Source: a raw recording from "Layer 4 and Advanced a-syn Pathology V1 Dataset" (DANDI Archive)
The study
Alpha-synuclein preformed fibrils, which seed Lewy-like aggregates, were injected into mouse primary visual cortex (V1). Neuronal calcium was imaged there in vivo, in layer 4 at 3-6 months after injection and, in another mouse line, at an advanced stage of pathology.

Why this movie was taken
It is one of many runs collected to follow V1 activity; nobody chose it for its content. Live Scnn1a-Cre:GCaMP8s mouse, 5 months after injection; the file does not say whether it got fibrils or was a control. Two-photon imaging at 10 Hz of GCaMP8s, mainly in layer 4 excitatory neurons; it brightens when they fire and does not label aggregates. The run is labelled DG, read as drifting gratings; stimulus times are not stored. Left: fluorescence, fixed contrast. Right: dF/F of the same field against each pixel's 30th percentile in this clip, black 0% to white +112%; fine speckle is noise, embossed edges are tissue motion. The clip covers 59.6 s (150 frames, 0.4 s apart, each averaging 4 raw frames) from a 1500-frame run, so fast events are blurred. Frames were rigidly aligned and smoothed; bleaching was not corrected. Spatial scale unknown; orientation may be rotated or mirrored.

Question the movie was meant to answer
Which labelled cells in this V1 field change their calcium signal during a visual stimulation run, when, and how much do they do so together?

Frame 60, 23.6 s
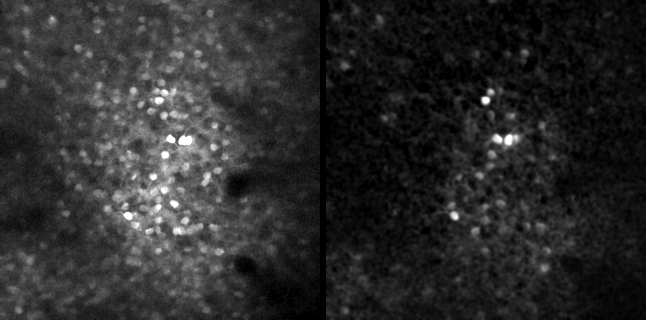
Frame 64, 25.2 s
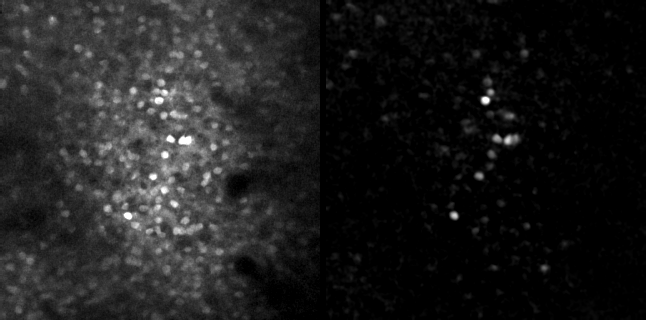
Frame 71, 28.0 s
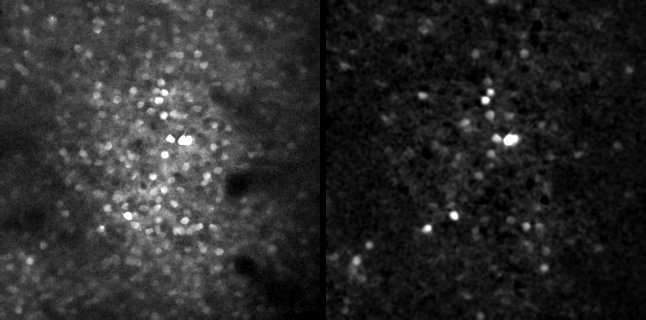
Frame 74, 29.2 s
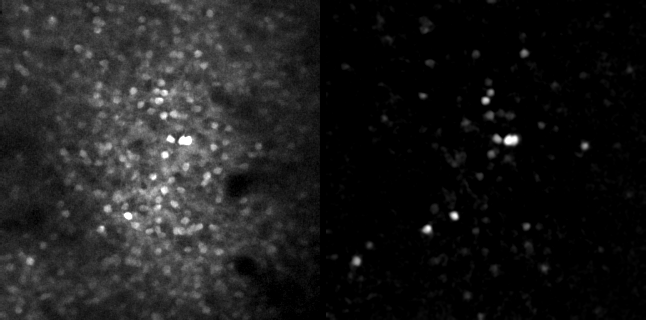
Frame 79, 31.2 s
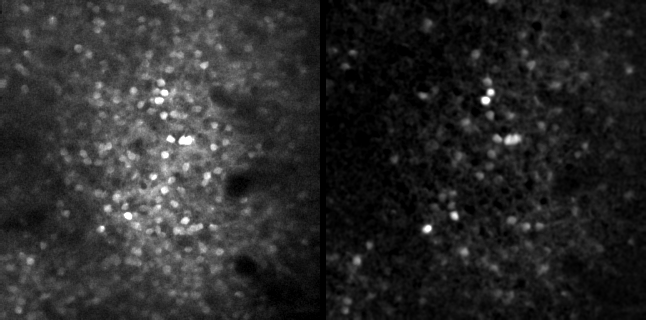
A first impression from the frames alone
Shared neuropil drive is paced at about 4 s, but the strongest somata ignore the pacing. Seen: troughs recur near 21.2, 25.2, 29.2, 33.2, 37.6, 40.8, 45.2, 49.2, 53.2-54.8 and 57.2 s. Ensemble membership tends to change just after a trough, yet several somata stay bright through consecutive troughs (29.2 and 30.4 s are the clearest). Known: GCaMP8s decays too fast to bridge several seconds without renewed firing. Inference: two signals coexist, a paced input shared by many neurites, probably the grating cycle, and slower cell-specific drive. Layer 4 somata would be expected to follow thalamic input more closely than this.

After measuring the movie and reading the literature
Brightest visual-cortex cells also follow the four-second rhythm
During visual stimulation the field of visual cortex brightened and dimmed about every 4 seconds, and in this recording 18 of 20 cells that stayed bright for 8 seconds or more carried the same rhythm on top of their plateau, though it was a small part of their signal.

What could not be tested comes first: there is no stimulus log, only 60 s of each 150 s run, and no run with another trial length. The test of pacing within long bright episodes is clear in one of three testable grating runs.

In this layer 4 field the diffuse signal between cell bodies rises and falls about every 4 s. The first reader saw this correctly: the listed troughs are real minima and the strongest spectral peak is at 0.25 Hz. One clip is modest evidence (p=0.075 after searching all frequencies), but neuropil peaks at 0.250-0.255 Hz in 4 of 4 grating-labelled runs, from three mice, and in 0 of 2 spontaneous runs. Motion does not follow the rhythm and its size scales with brightness. A 4 s stimulus cycle is the obvious, but inferred, cause. Frame averaging is an unlikely source, since an aliased fast rhythm would have to match across mice and vanish in spontaneous runs.

The claim that the strongest somata ignore the pacing fails in its strict form. Over the clip 39 of the 40 strongest are modulated in phase with neuropil. Several do stay bright for 8-16 s through two or more troughs, but in unclipped pixels, with full neuropil subtraction and within the episode only, 18 of 20 are in phase, at 0.055 dF/F. Neuropil in the same windows gives 0.055; sham discs beside the cells give zero. In the other two testable grating runs the counts are 10 of 15 and 13 of 19, not significant.

A milder version of the reader's claim holds. As a share of its own range, a strong cell is paced less than a weak one (4.4% against 7.0% here; significant in three of four grating runs), and its 0.25 Hz signal-to-noise is slightly lower in all four, significantly in one. The eye therefore sees plateaus; display clipping hides more.

The slow part need not be visual. Long episodes occur in 23% and 19% of active cells in spontaneous runs, against 12-23% in grating runs, and bright-through-trough cells are no more frequent than in shifted traces. Sequential directions could also contribute; that is untested. Indicator decay near 0.2 s suggests continued firing.

No source paper was found. The nearest opened paper shows that V1 neuropil follows gratings more reliably than nearby somata, in layer 2/3; soma/neuropil divergence is reported in this layer 4 line. What remains is a small layer 4 measurement from one run. The injection is unknown, so nothing here bears on synuclein. The rhythm is real, the contrast overstated, and the likely cause ordinary.

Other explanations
(1) The reader's strict version, strong somata exempt from the paced signal: against, 39/40 in phase over the clip and 18/20 within episodes; for, a smaller share of their own range in 3 of 4 DG runs and two weak in-episode runs. About 10% as stated; the milder version, that pacing is proportionally smaller, is supported.
(2) Somatic modulation is residual neuropil or out-of-focus light: for, same phase and similar size, and weak cells in the same windows show 0.014; against, it survives full subtraction and sham discs give 0.000. Light from above and below the soma itself is not excluded. About 10%.
(3) Plateaus are tuned responses to neighbouring directions shown in order: for, small population bumps near 32 and 48 s; against, similar episodes and a 47 s bump in spontaneous runs. About 25% as a contributor; untested without a log.
(4) Motion, focus or light leak: under 4%.
(5) Processing: averaging four raw frames could alias a rhythm near 2.25 or 2.75 Hz (breathing) to 0.25 Hz, but it is strongly attenuated by averaging and would have to match across three mice and vanish in spontaneous runs. Under 3%.
(6) Slow indicator decay: published half-decay about 0.2 s in one preparation, too short; under 5%.
(7) Fibril pathology: injection unknown, untestable.

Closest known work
Nearest: PMC5519560 (opened): V1 layer 2/3 neuropil responses to moving gratings are stronger and more reliable than neighbouring somata. Same: clean, field-coherent neuropil response with more variable somata. Differs: layer 2/3, OGB/GCaMP6s, no fibrils, known trials. Left as new: only the layer 4 measurement that the response is preserved on top of 8-16 s plateaus, in one run.
PMC6971207 (opened): layer 4 Scnn1a-Cre somata and presumptive neuropil diverge as a phase-reversing grating becomes familiar. Same line and layer; differs in being a change over days.
PMC7728401 (abstract only): separates evoked from spontaneous activity in calcium imaging including mouse V1; same decomposition, different data.
PMC10060165 (opened): jGCaMP8 kinetics and strong neuropil signals.
PMC8643497 (opened): fibril-seeded mice, raised activity and synchrony in layer 2/3 somatosensory cortex; different area, no stimulus pacing.

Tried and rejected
Withdrawn on re-checking: that the oscillation is larger than neuropil's during plateaus; neuropil in the same windows is also 0.055. Stimulus-sequence recurrence: bumps near 32 and 48 s, but a spontaneous run gives 47 s. Trough-locked ensemble switching: at the null limit here, just above it in 1965, below it in the other two DG runs. Matching cells between the two 1305 DG runs: different fields, correlation 0.09. Bright-through-trough counts: not above chance. Motion and light leak. Sustained-cell counts vary with selection (18/19 in a check at full subtraction, 18/20). Negative controls: spontaneous runs and sham discs give nothing. Not runnable: stimulus log, full 1500 frames, other trial lengths.

